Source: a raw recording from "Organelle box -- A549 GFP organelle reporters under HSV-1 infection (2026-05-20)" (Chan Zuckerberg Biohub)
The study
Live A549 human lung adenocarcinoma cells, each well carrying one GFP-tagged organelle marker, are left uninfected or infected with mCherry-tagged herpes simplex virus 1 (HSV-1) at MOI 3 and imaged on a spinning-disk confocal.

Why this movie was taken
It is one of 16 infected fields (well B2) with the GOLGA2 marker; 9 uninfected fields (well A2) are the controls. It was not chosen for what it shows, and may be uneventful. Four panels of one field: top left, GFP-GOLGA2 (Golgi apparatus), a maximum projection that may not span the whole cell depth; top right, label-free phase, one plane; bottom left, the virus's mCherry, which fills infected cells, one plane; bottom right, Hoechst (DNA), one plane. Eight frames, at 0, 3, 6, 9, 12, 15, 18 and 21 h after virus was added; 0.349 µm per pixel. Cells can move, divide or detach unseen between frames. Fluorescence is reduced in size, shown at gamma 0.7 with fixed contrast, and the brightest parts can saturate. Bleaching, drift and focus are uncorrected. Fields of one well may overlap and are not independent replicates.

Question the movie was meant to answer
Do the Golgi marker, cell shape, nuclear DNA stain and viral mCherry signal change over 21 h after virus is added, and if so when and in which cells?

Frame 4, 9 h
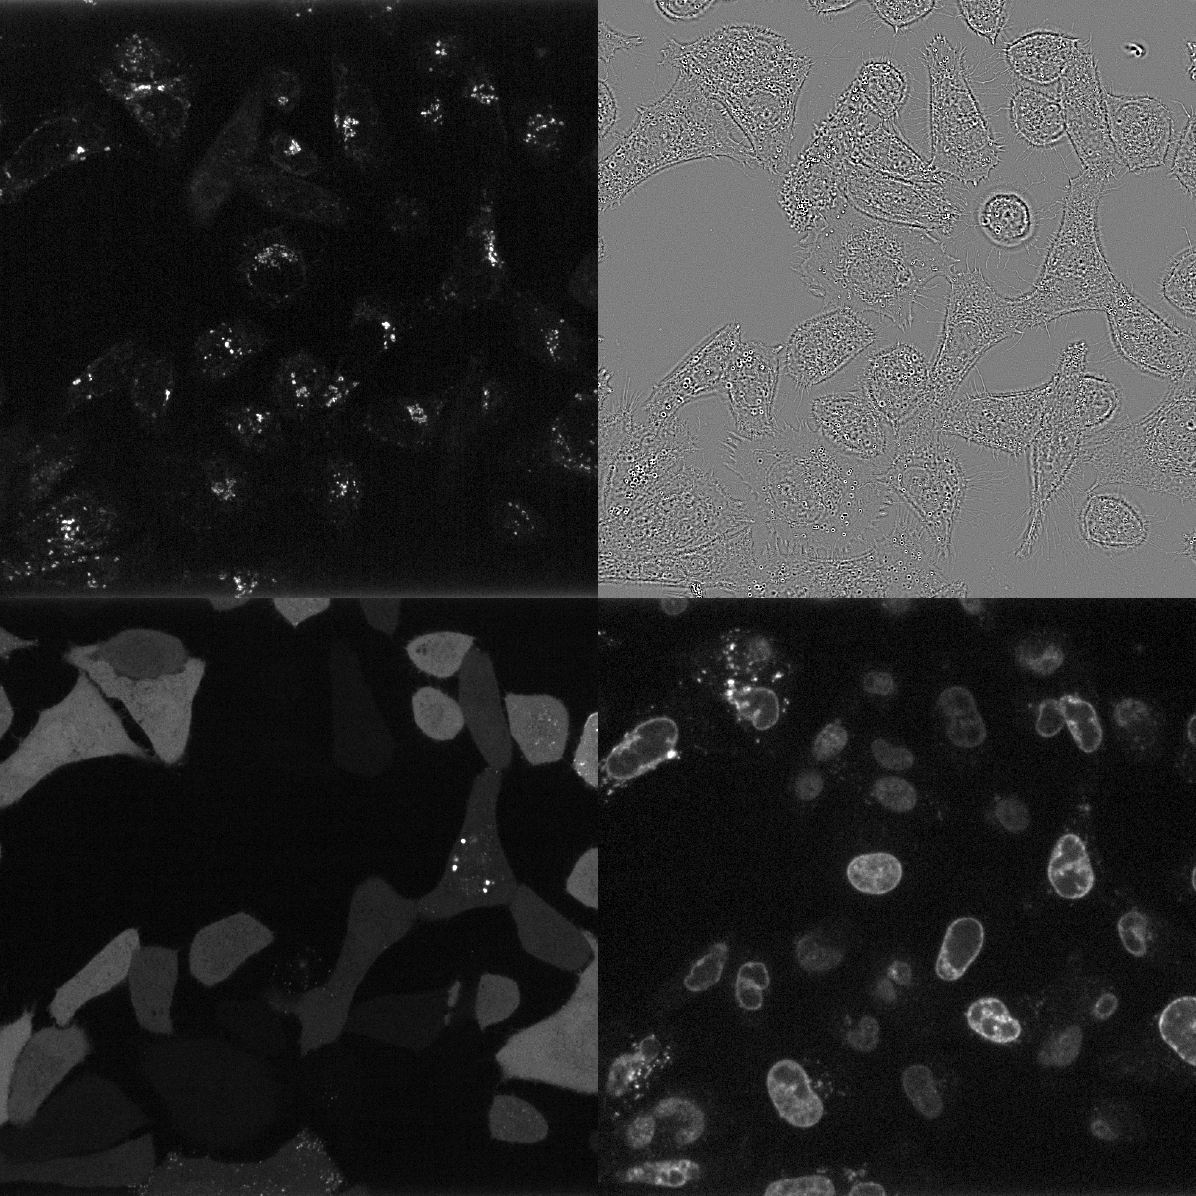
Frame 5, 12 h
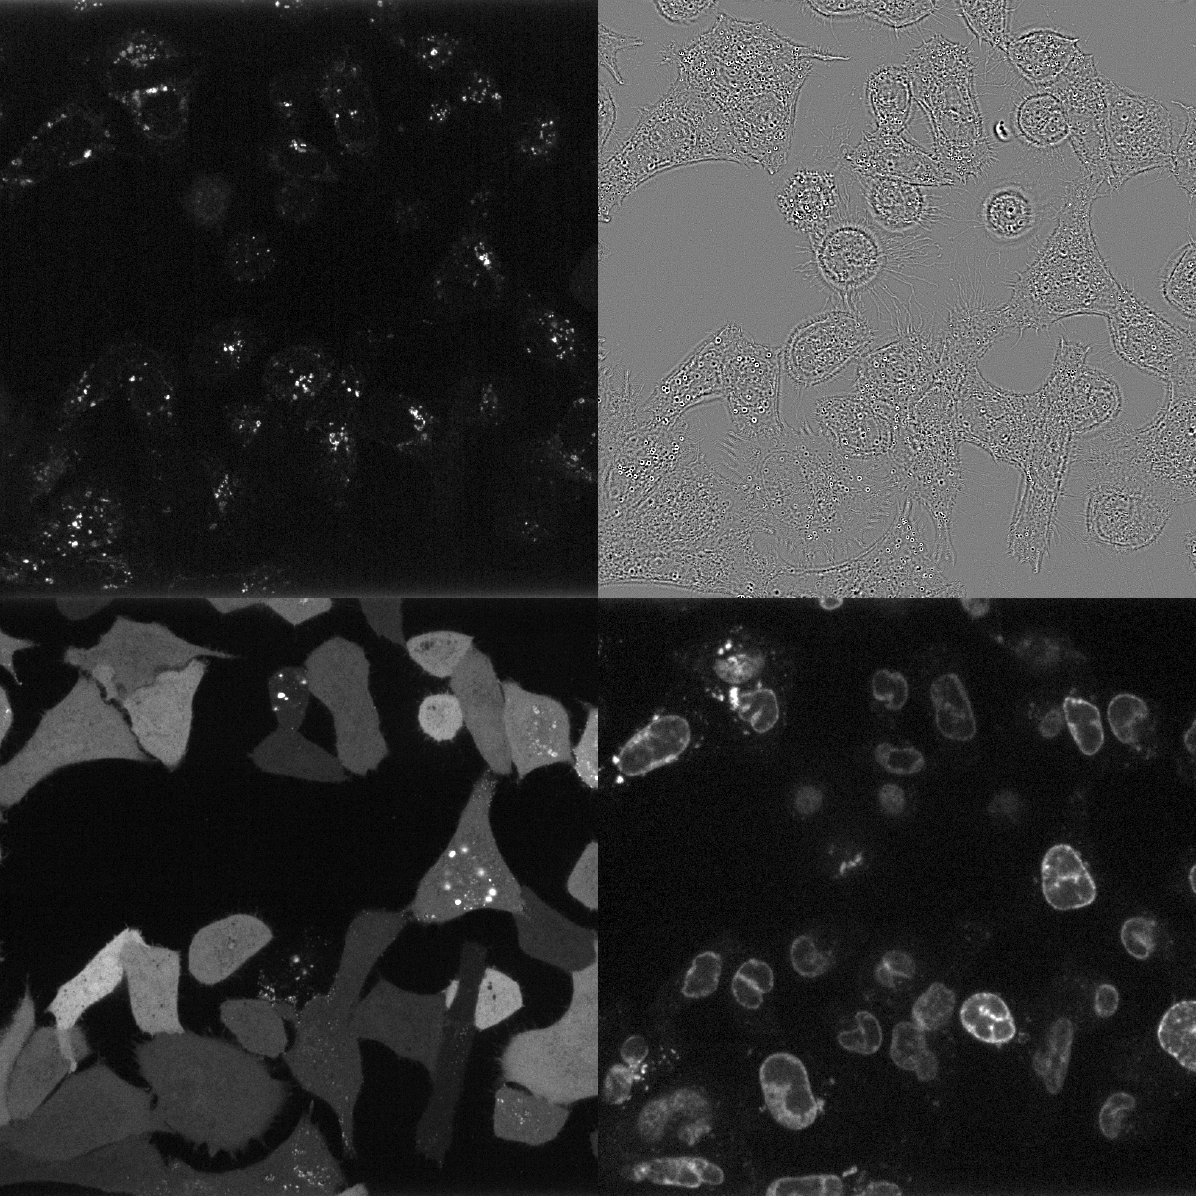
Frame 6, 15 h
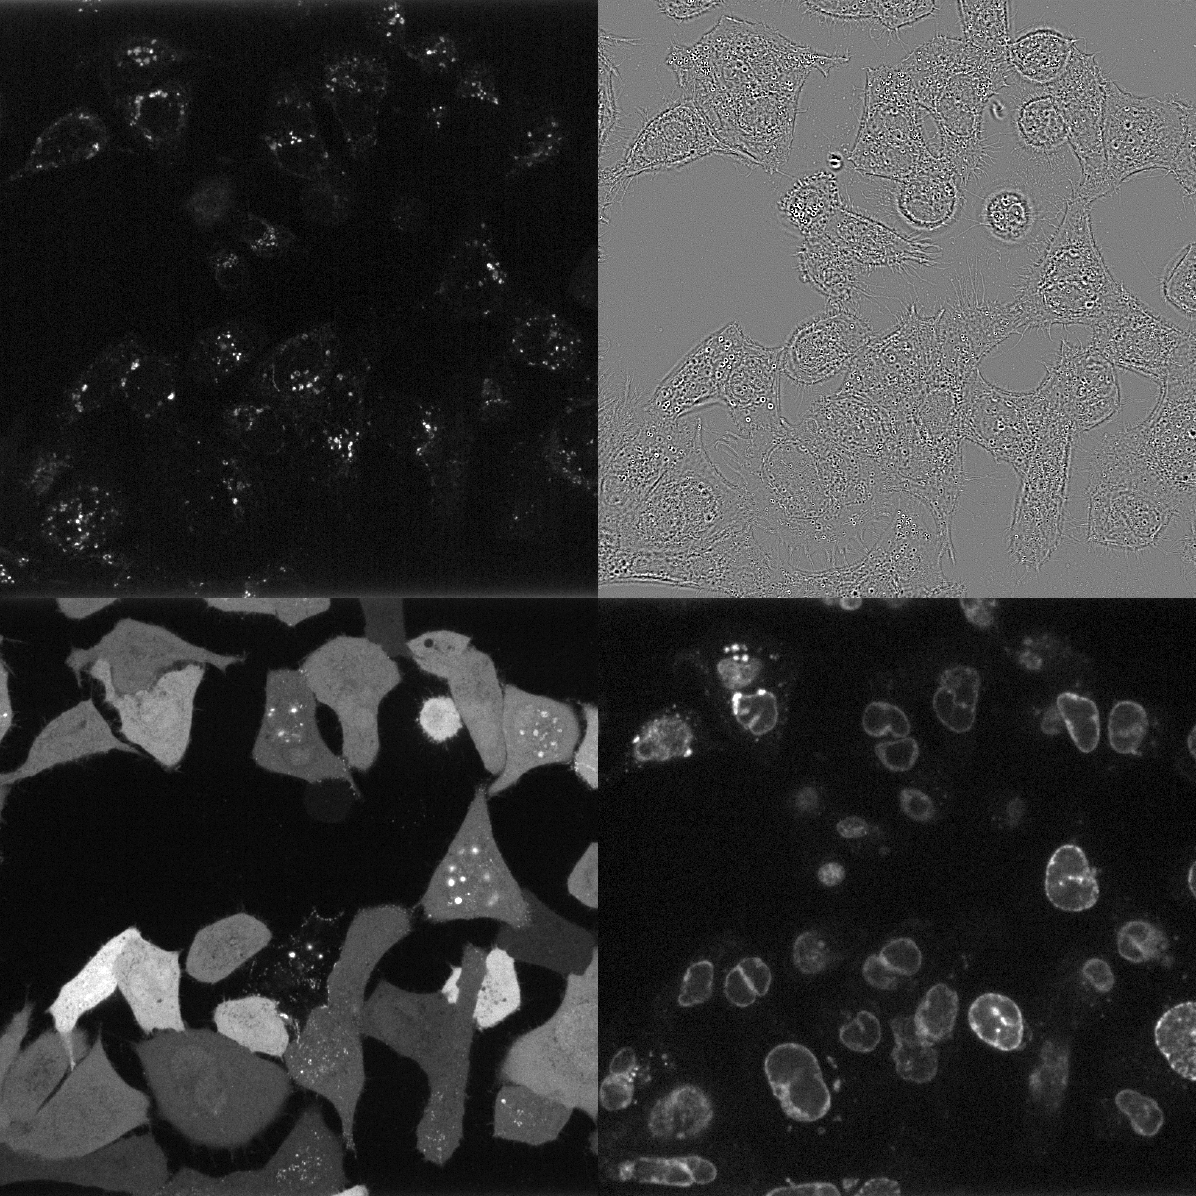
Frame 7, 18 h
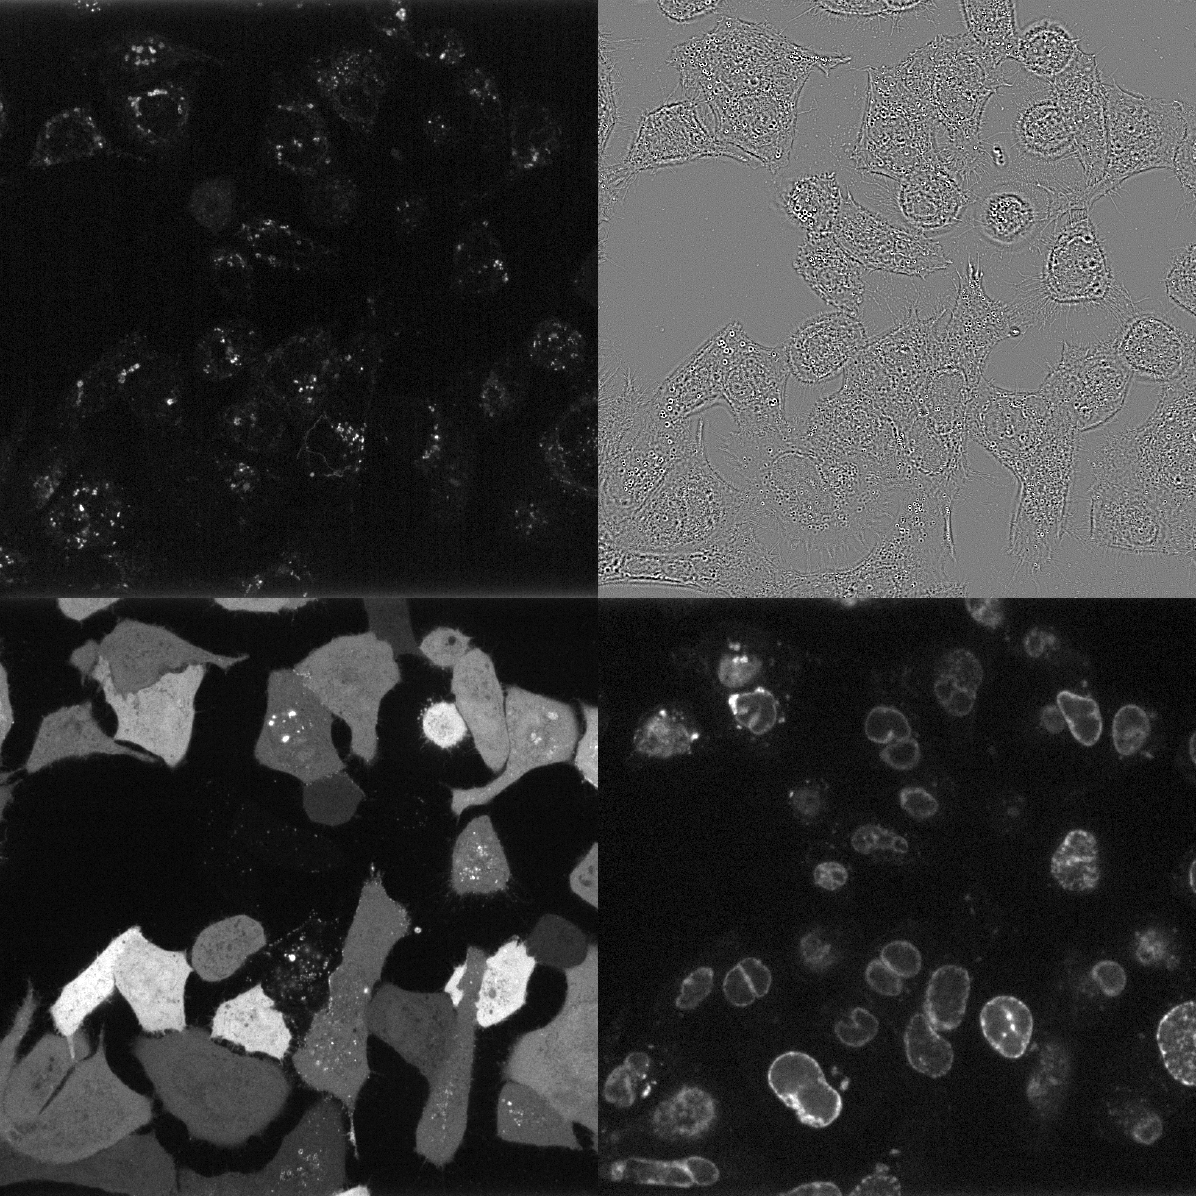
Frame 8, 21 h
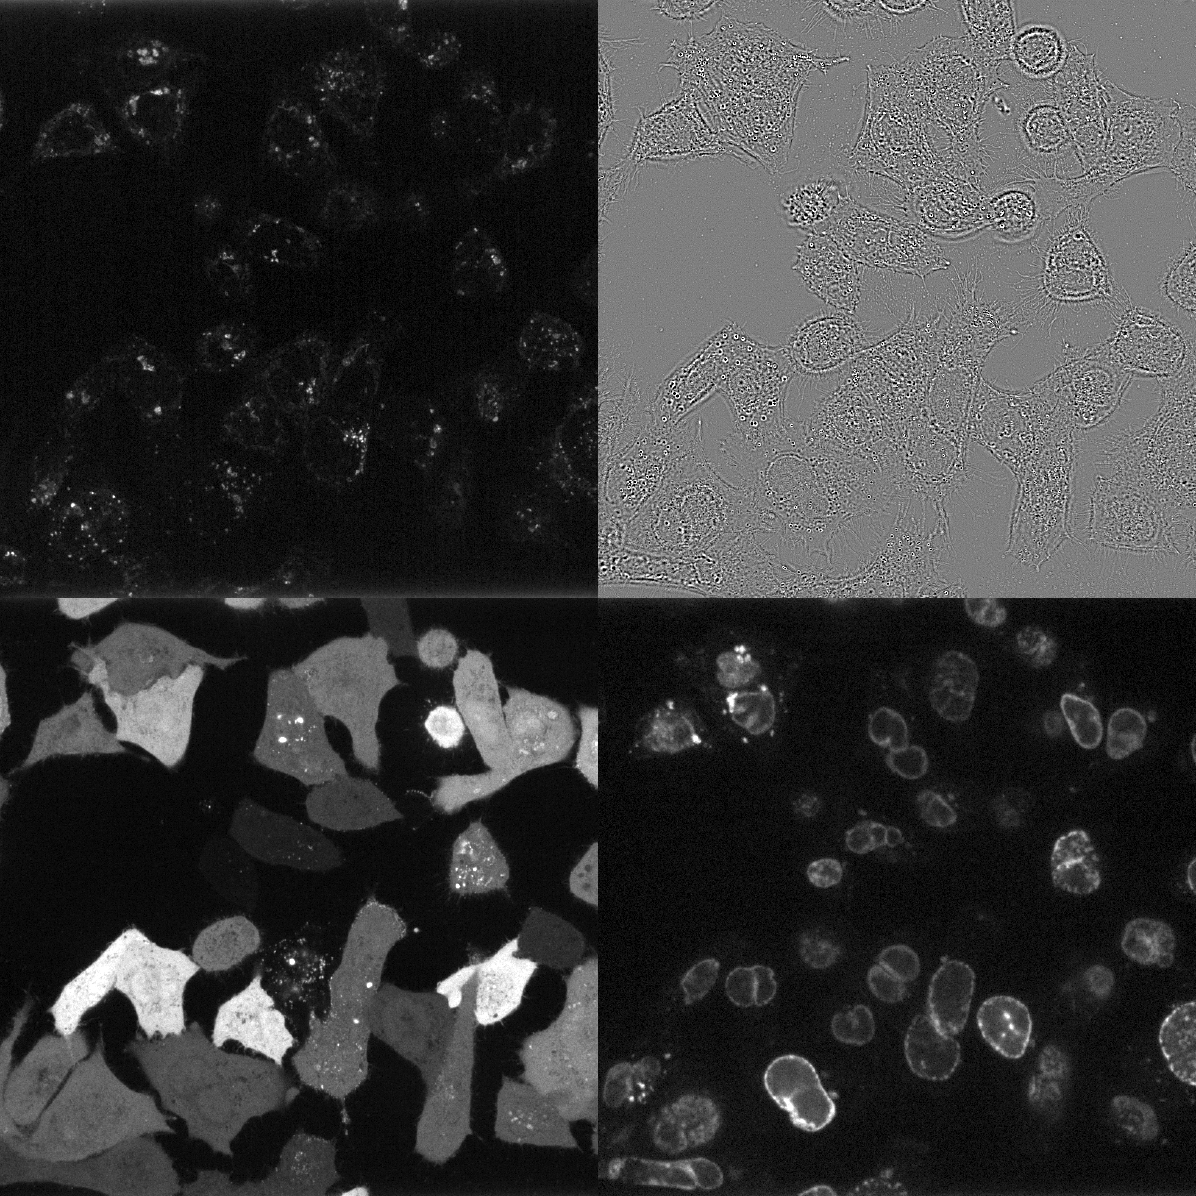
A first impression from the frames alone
A division completed inside an infected sheet, with both daughters turning positive later. Seen: condensed chromosomes in an mCherry-negative cell at 12 h, two negative daughters regathering GOLGA2 puncta at 15 h, DNA-poor holes at 18 h, and diffuse mCherry in both by 21 h, clear in the longer daughter and faint in its sister. The longer daughter's nucleus becomes a chain of hollow lobes. Established: HSV-1 usually blocks division, although a minority of infected cells divide. Inference: either a delayed genome passed through mitosis and was shared unequally, or virus arrived after division. The lobed nucleus could come from missegregation, from replication compartments, or from both.

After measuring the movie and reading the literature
Late cell division, then both daughters become infected
In a well where nearly every cell was already making the virus's red protein, one cell that showed none divided at about 12 hours, and within six to nine hours both of its daughters began to glow, one more than the other; whether the virus came through the division or arrived afterwards cannot be told.

No test in this dataset can say where the daughters' virus came from: there is no genome label, early reporter or neutralising antibody. What is shown is one lineage.

By 12 h, 30 of 33 scored nuclei in this field were mCherry-positive. A negative cell, spread and with a large bright nucleus until 9 h, was round at 12 h with a ragged chromosome plate and scattered Golgi dots. At 15 h two adjoining small cells stood there, both negative. At 18 h the longer one was positive (15.7 grey levels; 12 empty boxes 10.5-12.3) while its sister was borderline (12.7). At 21 h both were positive (30.8 and 16.8; boxes 10.2-11.8). The longer daughter's nucleus became a chain of hollow lobes. That these are daughters is inferred across 3 h gaps. Hoechst and mCherry are single planes, so projection did not make the signal, but plane height can distort the brightness ratio.

Two of three other infected fields contain a comparable pair, B2_9 and B2_12, dividing between 3 and 6 h with both daughters positive at 9 h. None repeats the late timing. Two uninfected fields divided and stayed negative.

Division is not needed for late onset. Among eight cells negative at 12 h in four fields, this mother divided, four turned positive undivided (15-18 h) and three gave no clear result. I therefore slightly favour late acquisition of virus (about 55%), consistent with reported secondary infection. Against it, hollow lobes and mCherry appeared within 3-6 h of division, though 10 of 34 nuclei in this field were positive by 6 h. A dormant genome carried through mitosis remains open (about 40%).

The daughters' difference does not show unequal inheritance. In B2_9 the sister ratio began at 1.8 and reversed to 0.52; in B2_12 it stayed near 1. One daughter being ahead is enough.

The lobed nucleus probably combines irregular exit from mitosis, since material trailed at 15 h before mCherry, with replication compartments pushing chromatin outward (abstracts). Evidence is mixed: uninfected daughters are often waisted, sometimes lastingly, but 0 of 8 pairs formed hollow chains, and an undivided B2_12 cell formed two hollow lobes.

The nearest work, Drayman and colleagues, found that 14% of infected cells divided after reporter onset and most then stopped making reporter. Here onset followed division. That order, in one late lineage and two early pairs from one well, is all that is left as new. The record has no paper. Frequent imaging with labelled genomes and antibody after entry would decide.

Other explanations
1. Silent genome carried through mitosis, about 40%. For: MOI 3 means most cells met virus at 0 h (established); the two early pairs (B2_9, B2_12) were positive at 9 h, too early for second-round virus, which fits exposure before division (inference; inoculum removal is not recorded, so uptake after division is possible). Both daughters convert in one window. Against: 4 of 4 other clearly convertible late cells turned on without division, so division explains nothing that is needed; onset at 18-21 h is later than nearly all cells.
2. Undetected ICP0 in the mother causing faulty mitosis, about 10%, overlapping with 1. For: ragged plate, trailing material. Against: no mCherry; division completed; one frame may just be prometaphase; uninfected daughters are also often lobed or waisted.
3. Immigrant cells, not daughters, about 4%. Against: position, pairing, mother gone.
4. Passive uptake or bleed-through of mCherry, about 2%. Against: diffuse, cell-edged, rising, with nuclear change.
5. Lobes from replication compartments alone, about 25%; from missegregation alone, about 15%. Controls: of 8 division pairs viewed in two uninfected fields, several have waisted or lobed daughters, some persisting to the last frame, but 0 of 8 became a chain of hollow lobes (by eye).

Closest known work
PMC5676043 (Drayman 2017; opened) is nearest: time-lapse of an HSV-1 reporter in human cancer cells, MOI 0.5, 12 h. 14% of infected cells divided after reporter onset; 70% of the dividers had a lower slope afterwards, on average no new expression. Same: completed division during HSV-1 infection, live. Differs: reporter on before division there; here the mother was negative and both daughters rose after it. What is left as new: only the order of events in one late lineage (plus two early pairs).
PMC3447814 (opened by keyword): ICP0 dismantles centromeres; cells expressing it before mitosis stall and divide without segregation. Same: a route to abnormal nuclei. Differs: no late-positive daughters.
PMC10374626 (opened by keyword): HSV-1 in HeLa, A549, fibroblasts; late cells in early states assigned to secondary infection. Same: late onset. Differs: fixed, mitotic cells excluded.
PMC6146703 (abstract only): adenovirus genomes attach to mitotic chromatin and are shared equally. Different virus.
PMC5378911, PMC6832731 (abstracts only): replication compartments push chromatin to the nuclear edge, as in the hollow nuclei.

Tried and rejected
- Fixed-threshold negative count: scored uninfected and 0 h nuclei as positive; replaced by subtraction of each field's early frames (both controls zero in every frame).
- z-scores at 18 h in a check: background box contained a bright edge; replaced by 12 empty boxes.
- Daughter Hoechst integrals (89,880 vs 149,830): one optical plane, not DNA content.
- Unequal genome sharing: not supported; B2_9 ratio reversed. In B2_9 the two daughters touch, so their later readings rest on nuclear position.
- My earlier statement that uninfected lobed daughters smooth out: true for one A2_6 pair but not all; withdrawn as a general claim.
- B2_12 right-hand rounded cell: one cell with a two-lobed nucleus, not a division. It also shows that hollow lobes can arise without completed division, which weakens missegregation as the cause.
- B2_9 rounded cell at 3 h: outcome unclear, not counted.

